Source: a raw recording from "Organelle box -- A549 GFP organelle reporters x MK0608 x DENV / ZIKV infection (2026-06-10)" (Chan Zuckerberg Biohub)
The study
Live human A549 lung adenocarcinoma cells carrying one GFP organelle marker and one mCherry virus reporter are filmed with or without virus (dengue or Zika), and with the viral replication inhibitor MK-0608 or its solvent DMSO.

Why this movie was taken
It is one field of many in a systematic collection, not chosen for what it shows. This is well C1: dengue virus plus DMSO, without the drug. Other movies cover uninfected and MK-0608 wells. Top left: GFP-SEC61B, marking endoplasmic reticulum (maximum projection, perhaps not the cells' whole depth). Top right: label-free phase, one plane. Bottom left: mCherry pAL40, a dengue infection sensor; from general knowledge, not the record, such sensors are anchored in the endoplasmic reticulum and move into the nucleus once the viral protease cuts them. Bottom right: merge, GFP green, mCherry magenta. Spinning-disk confocal, 0.352 µm per pixel. Only 4 frames, at 0, 6, 12 and 18 h after the first; filming began a few hours after virus was added, exact delay and dose not given. Cells can move, divide or detach unseen between frames. Contrast is fixed, gamma 0.7; bright parts can saturate. Bleaching, drift and focus are uncorrected.

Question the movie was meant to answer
Do the sensor's location, the endoplasmic reticulum marker and cell appearance change over 18 h in the dengue well without drug, and in which cells?

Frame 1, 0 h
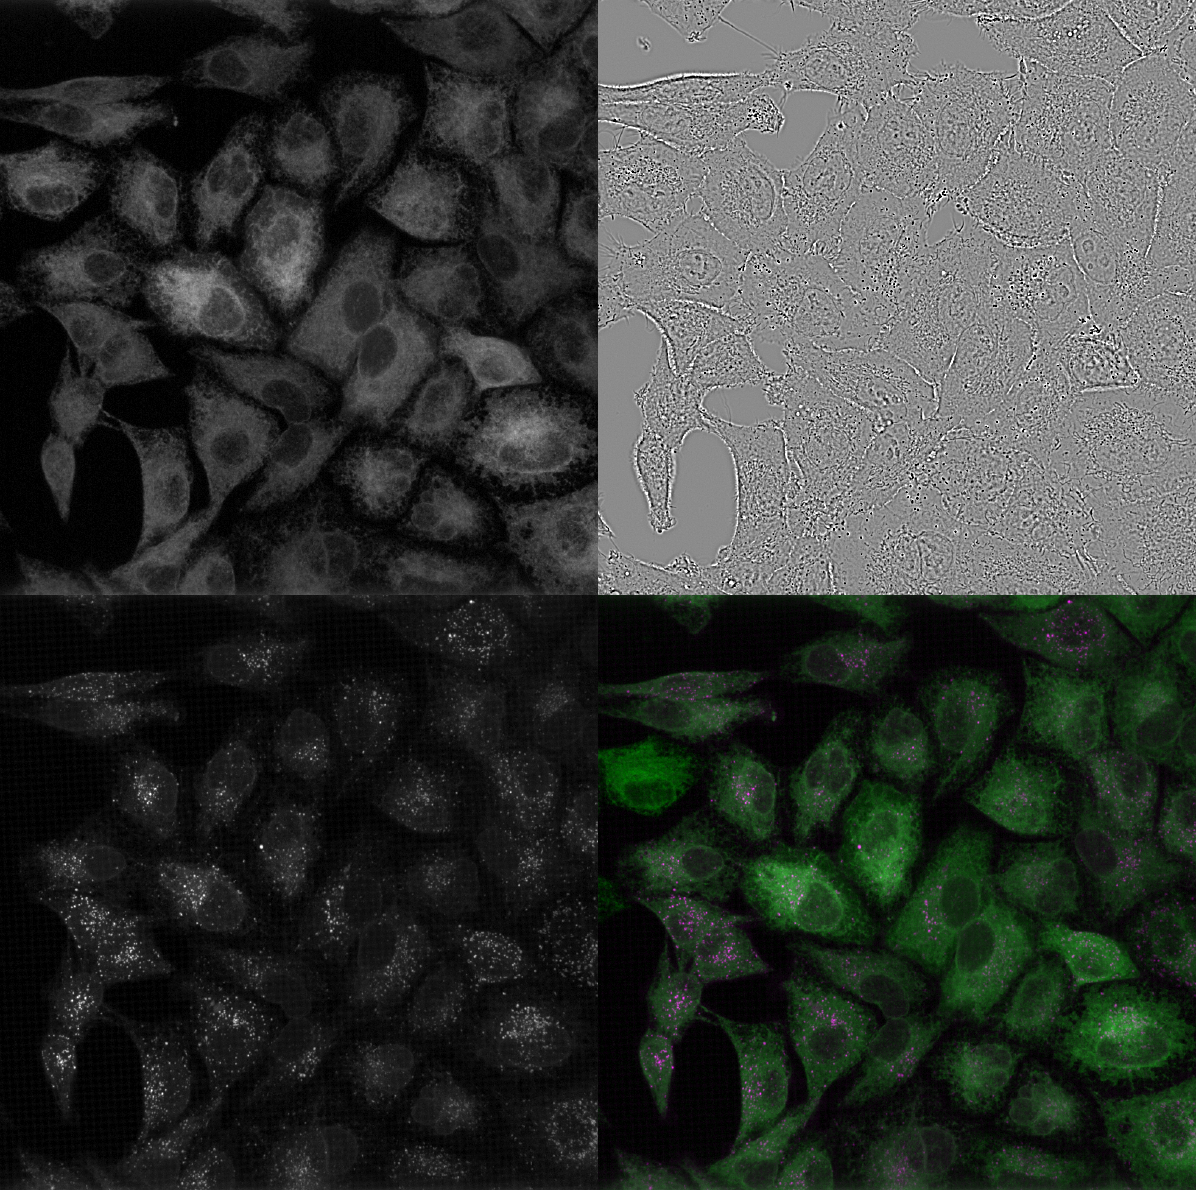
These A549 lung epithelial cells carry two reporters on the membrane dengue exploits. GFP-SEC61B, a subunit of the translocon that passes new proteins into or across the endoplasmic reticulum (ER), marks that organelle. In other work, dengue RNA is translated at the ER into one polyprotein, which host proteases and viral NS2B-NS3 cut apart, and replication then proceeds in vesicles pushed into the ER membrane. The pAL40 sensor should sit on the ER until NS2B-NS3 releases its mCherry to the nucleus, so nuclear mCherry would report viral protease activity, not viral entry. With only DMSO present, nothing blocks replication.

At this point no cell clearly shows sensor cleavage. No nucleus is filled with mCherry: the signal over nuclei only matches the faint cytoplasmic haze, and with the nuclear rim this fits an ER-anchored sensor, as in uninfected wells. The bright, often perinuclear puncta are probably sensor accumulating in lysosomes, where mCherry resists degradation, though aggregates are possible. The ER looks ordinary: a lacy network thinning toward the periphery and continuous with the nuclear envelope. A few nuclei are already lobed or indented, so that shape alone does not report infection. Cells differ in GFP level, and one bright GFP cell has almost no mCherry, so it could be infected without the sensor revealing it. The cells are spread and attached, with a few gaps still open in the layer. Early infection remains possible, with too little protease to detect.

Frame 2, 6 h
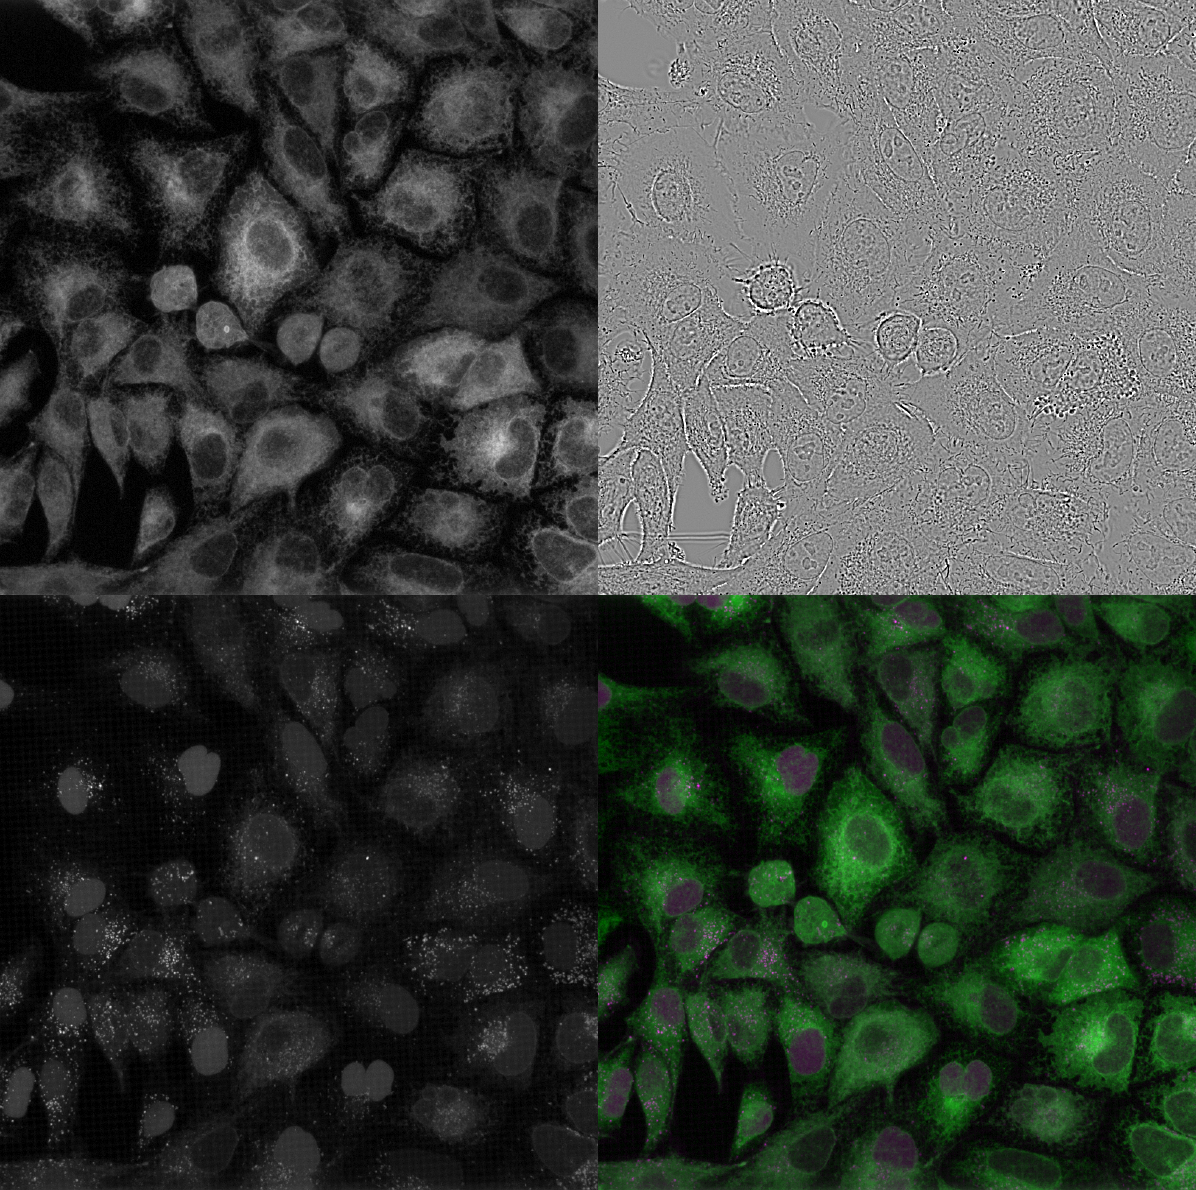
Dengue protease activity has probably become detectable in many cells, which fits translation of the viral polyprotein and build-up of NS2B-NS3. Nuclei that were unfilled at 0 h now fill evenly with mCherry, the strongest about three times brighter than any nucleus sampled then, as expected if the sensor has been cut from the ER and imported. The response is graded: some nuclei are strong, many faint, and others unchanged, probably reflecting differences in viral dose, infection timing or sensor level. Several positive cells keep their puncta, so that older pool seems not to be what is released.

GFP-SEC61B gathers beside the nucleus in several strongly positive cells, including ones with indented or paired nuclei. This could be early ER remodelling around replication sites. A similar gathering lies beside a barely positive, bean-shaped nucleus, so it need not wait for strong sensor release. Uninfected cells also collect loose ER beside the nucleus, so gathering of this degree is not yet specific to dengue.

Two pairs of rounded cells are probably newly divided daughters, given their matched sizes, although infection-related rounding is possible. Most other cells remain spread, so sensor release precedes any widespread damage. Movement prevents matching most cells across 6 h.

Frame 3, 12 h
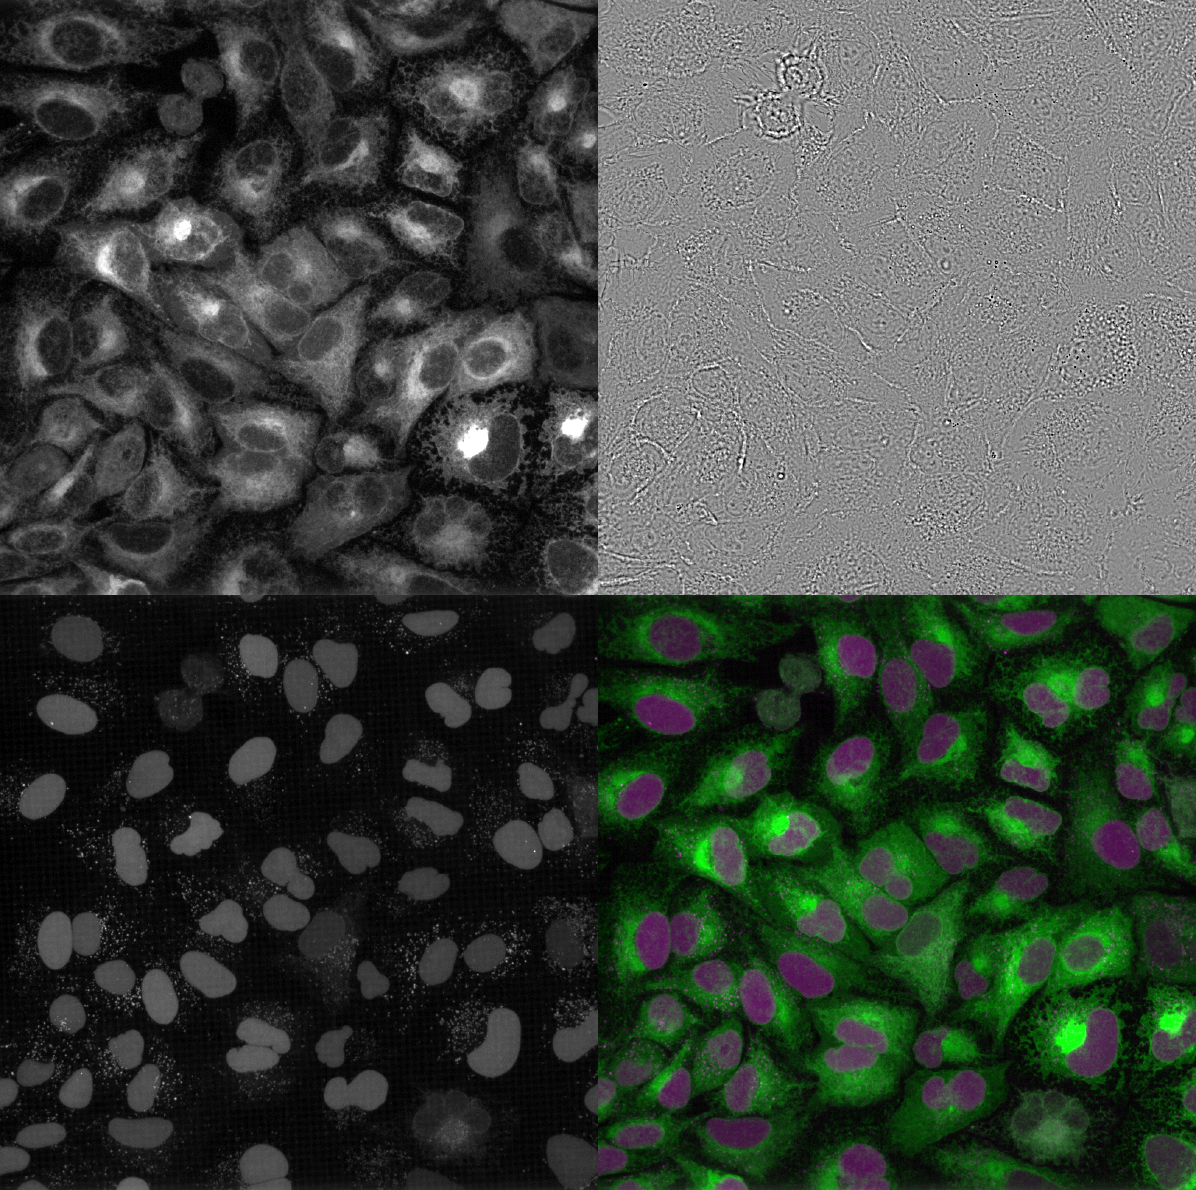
Dengue protease has now apparently acted in nearly every cell: their nuclei are filled with mCherry and little cytoplasmic haze remains, so most ER-anchored sensor has probably been cut. Such a near-synchronous response suggests that most cells were infected early and crossed the detection threshold at different times, rather than a second round of spread. One cell with a lobed nucleus still holds its sensor in a perinuclear haze, and a central cell has only a faint nucleus; both lack a dense ER cluster.

Elsewhere GFP-SEC61B packs beside many nuclei, often in a nuclear indentation and occasionally as a ring. The most extreme cell is probably the one with the barely positive, bean-shaped nucleus at 6 h: its nuclear mCherry has roughly tripled, and its brightest ER patch has grown from about 10 to about 100 µm². This fits dengue gathering ER membrane into a replication compartment; in other work, dengue and Zika viruses build similar ring-shaped compartments beside the nucleus (PMC8699624). GFP-SEC61B aggregation could contribute, and strongly positive cells without clusters remain.

Most cells stay spread and have closed the remaining gaps in the layer; one rounded pair, with mCherry throughout both cells, is probably dividing.

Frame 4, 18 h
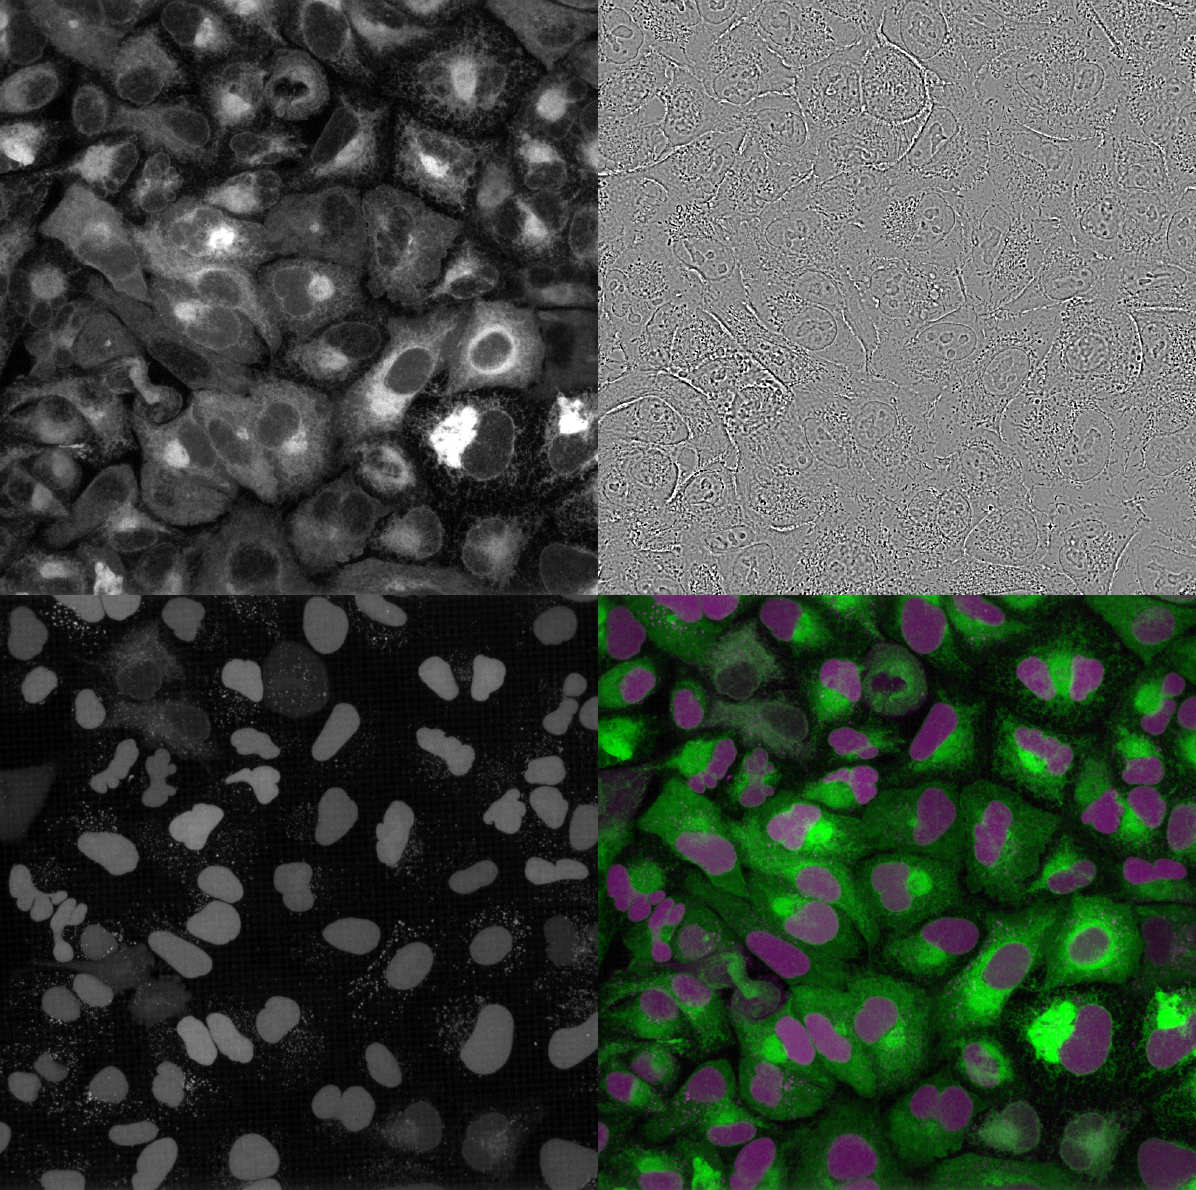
Infected cells have moved from sensor cleavage to wider reorganisation around the ER. GFP-SEC61B now packs beside more nuclei, often in an indentation, and the most extreme cell's cluster has become more ragged and about twice as large, near 200 µm², while its nuclear mCherry has hardly risen. In one apparently binucleate cell, the ER mass has become a solid wedge between two nuclei that remain about 17 µm apart. More nuclei are lobed, possibly deformed by this compartment, as Zika virus compartments dent nuclei in other work (PMC8699624), though crowding, faulty division or early damage could contribute. Near the extreme cell, one cell keeps a smooth perinuclear ER ring although its nucleus is well filled, so sensor release does not always bring clustering.

Protease activity is still not universal. The rounded pair has probably respread as two daughters, supporting division, and neither has a filled nucleus, as expected for uncleaved sensor. They may be uninfected or at an early stage. Two cells now lie where the sensor-retaining cell with the lobed nucleus was; their nuclei are faintly filled, so it may have divided and begun cleavage. Another rounded cell is probably in mitosis: ER surrounds a dark chromosome-shaped space and mCherry spreads throughout. It lies where a filled nucleus was at 12 h, so a sensor-positive cell may have entered division.

A shrunken, twisted cell may be dying: its mCherry, and a neighbour's, now fills the cell body where nuclei had been filled. Most cells remain attached, so widespread death has not followed by 18 h. Uninfected wells show neither filled nuclei nor such dense ER masses, which ties both to infection, but they do contain lobed nuclei.

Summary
Dengue translates its polyprotein at the endoplasmic reticulum (ER), where NS2B-NS3 helps cut it and can also free the sensor's mCherry to enter nuclei. At 0 h no nucleus was filled with mCherry, and GFP-SEC61B showed a lacy ER. By 6 h many nuclei contained mCherry at very different levels, so viral protease had probably accumulated unevenly. By 12 h most nuclei were strongly filled, leaving little cytoplasmic haze. Such a rapid rise fits mostly early infection better than successive rounds of spread. Loose ER gatherings lay beside nuclei in some cells at 6 h; dense masses were common at 12 h and more widespread at 18 h. In one cell that can be followed with fair confidence, the brightest ER patch grew from about 10 µm² at 6 h to 100 at 12 h and 200 at 18 h. More nuclei were indented or lobed by 18 h, although a few were from the start. Sensor release therefore preceded the widest ER and nuclear changes. Most cells stayed attached, a few kept intact sensor, and one twisted cell may have been dying.

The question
Largely answered for the population. The sensor's location clearly changes: nuclei are unfilled at 0 h, variably filled at 6 h and filled in most cells at 12 and 18 h. GFP-SEC61B packs beside many nuclei at 12 and 18 h, mainly in cells with nuclear sensor, although some such cells have no cluster. A minority, including the presumed daughters at 18 h, retain cytoplasmic sensor and lack extreme clusters. Phase shows scattered rounding but no general detachment. The control fields support a viral cause: uninfected cells, with DMSO or MK-0608, show neither filled nuclei nor dense ER masses over 18 h. In two dengue fields with MK-0608, nuclei fill later, yet dense ER masses are almost absent. Lobed nuclei occur in uninfected cells too, so their excess here is less securely viral. Each condition is one well, and six-hour gaps prevent following most cells, so order within individuals is largely inferred.

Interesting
First, sensor release and ER packing come apart. With MK-0608 many nuclei still fill by 18 h while the ER stays lacy. Protease translated from incoming genomes, or incomplete inhibition, may suffice to cut the sensor, whereas packing the ER may need the products of sustained replication. Confidence is moderate; stain NS3 and double-stranded RNA in both wells, and add a protease-dead sensor.

Second, ER masses sit in nuclear indentations. In other work dengue and Zika viruses form similar compartments, Zika's bending the nucleus into a bean shape; microtubules organise the Zika compartment but are not strictly needed to assemble it (PMC8699624), and movement of Zika ER clusters does not depend on them (PMC10754076). The masses may therefore deform nuclei without being hauled along microtubules. The association is clear but the cause uncertain; stain tubulin and lamin.

Third, the rounded pair at 12 h probably became two spread daughters with uncleaved sensor at 18 h, and the sensor-retaining cell with a lobed nucleus may have given two cells with faintly filled nuclei. Dividing cells may escape or delay infection, but a mitotic cell at 18 h lies where a filled nucleus was at 12 h, so infection may not block entry into division. Confidence is low from so few cells; film every 10 minutes with a cell-cycle reporter, then stain viral RNA.

Fourth, the bright mCherry puncta of 0 h are dimmer by 12 h, while nuclei fill. Puncta also dim in uninfected wells, though less, so bleaching or shared turnover explains part; less new sensor delivered to lysosomes could explain the rest. Use LysoTracker and unexposed fields.

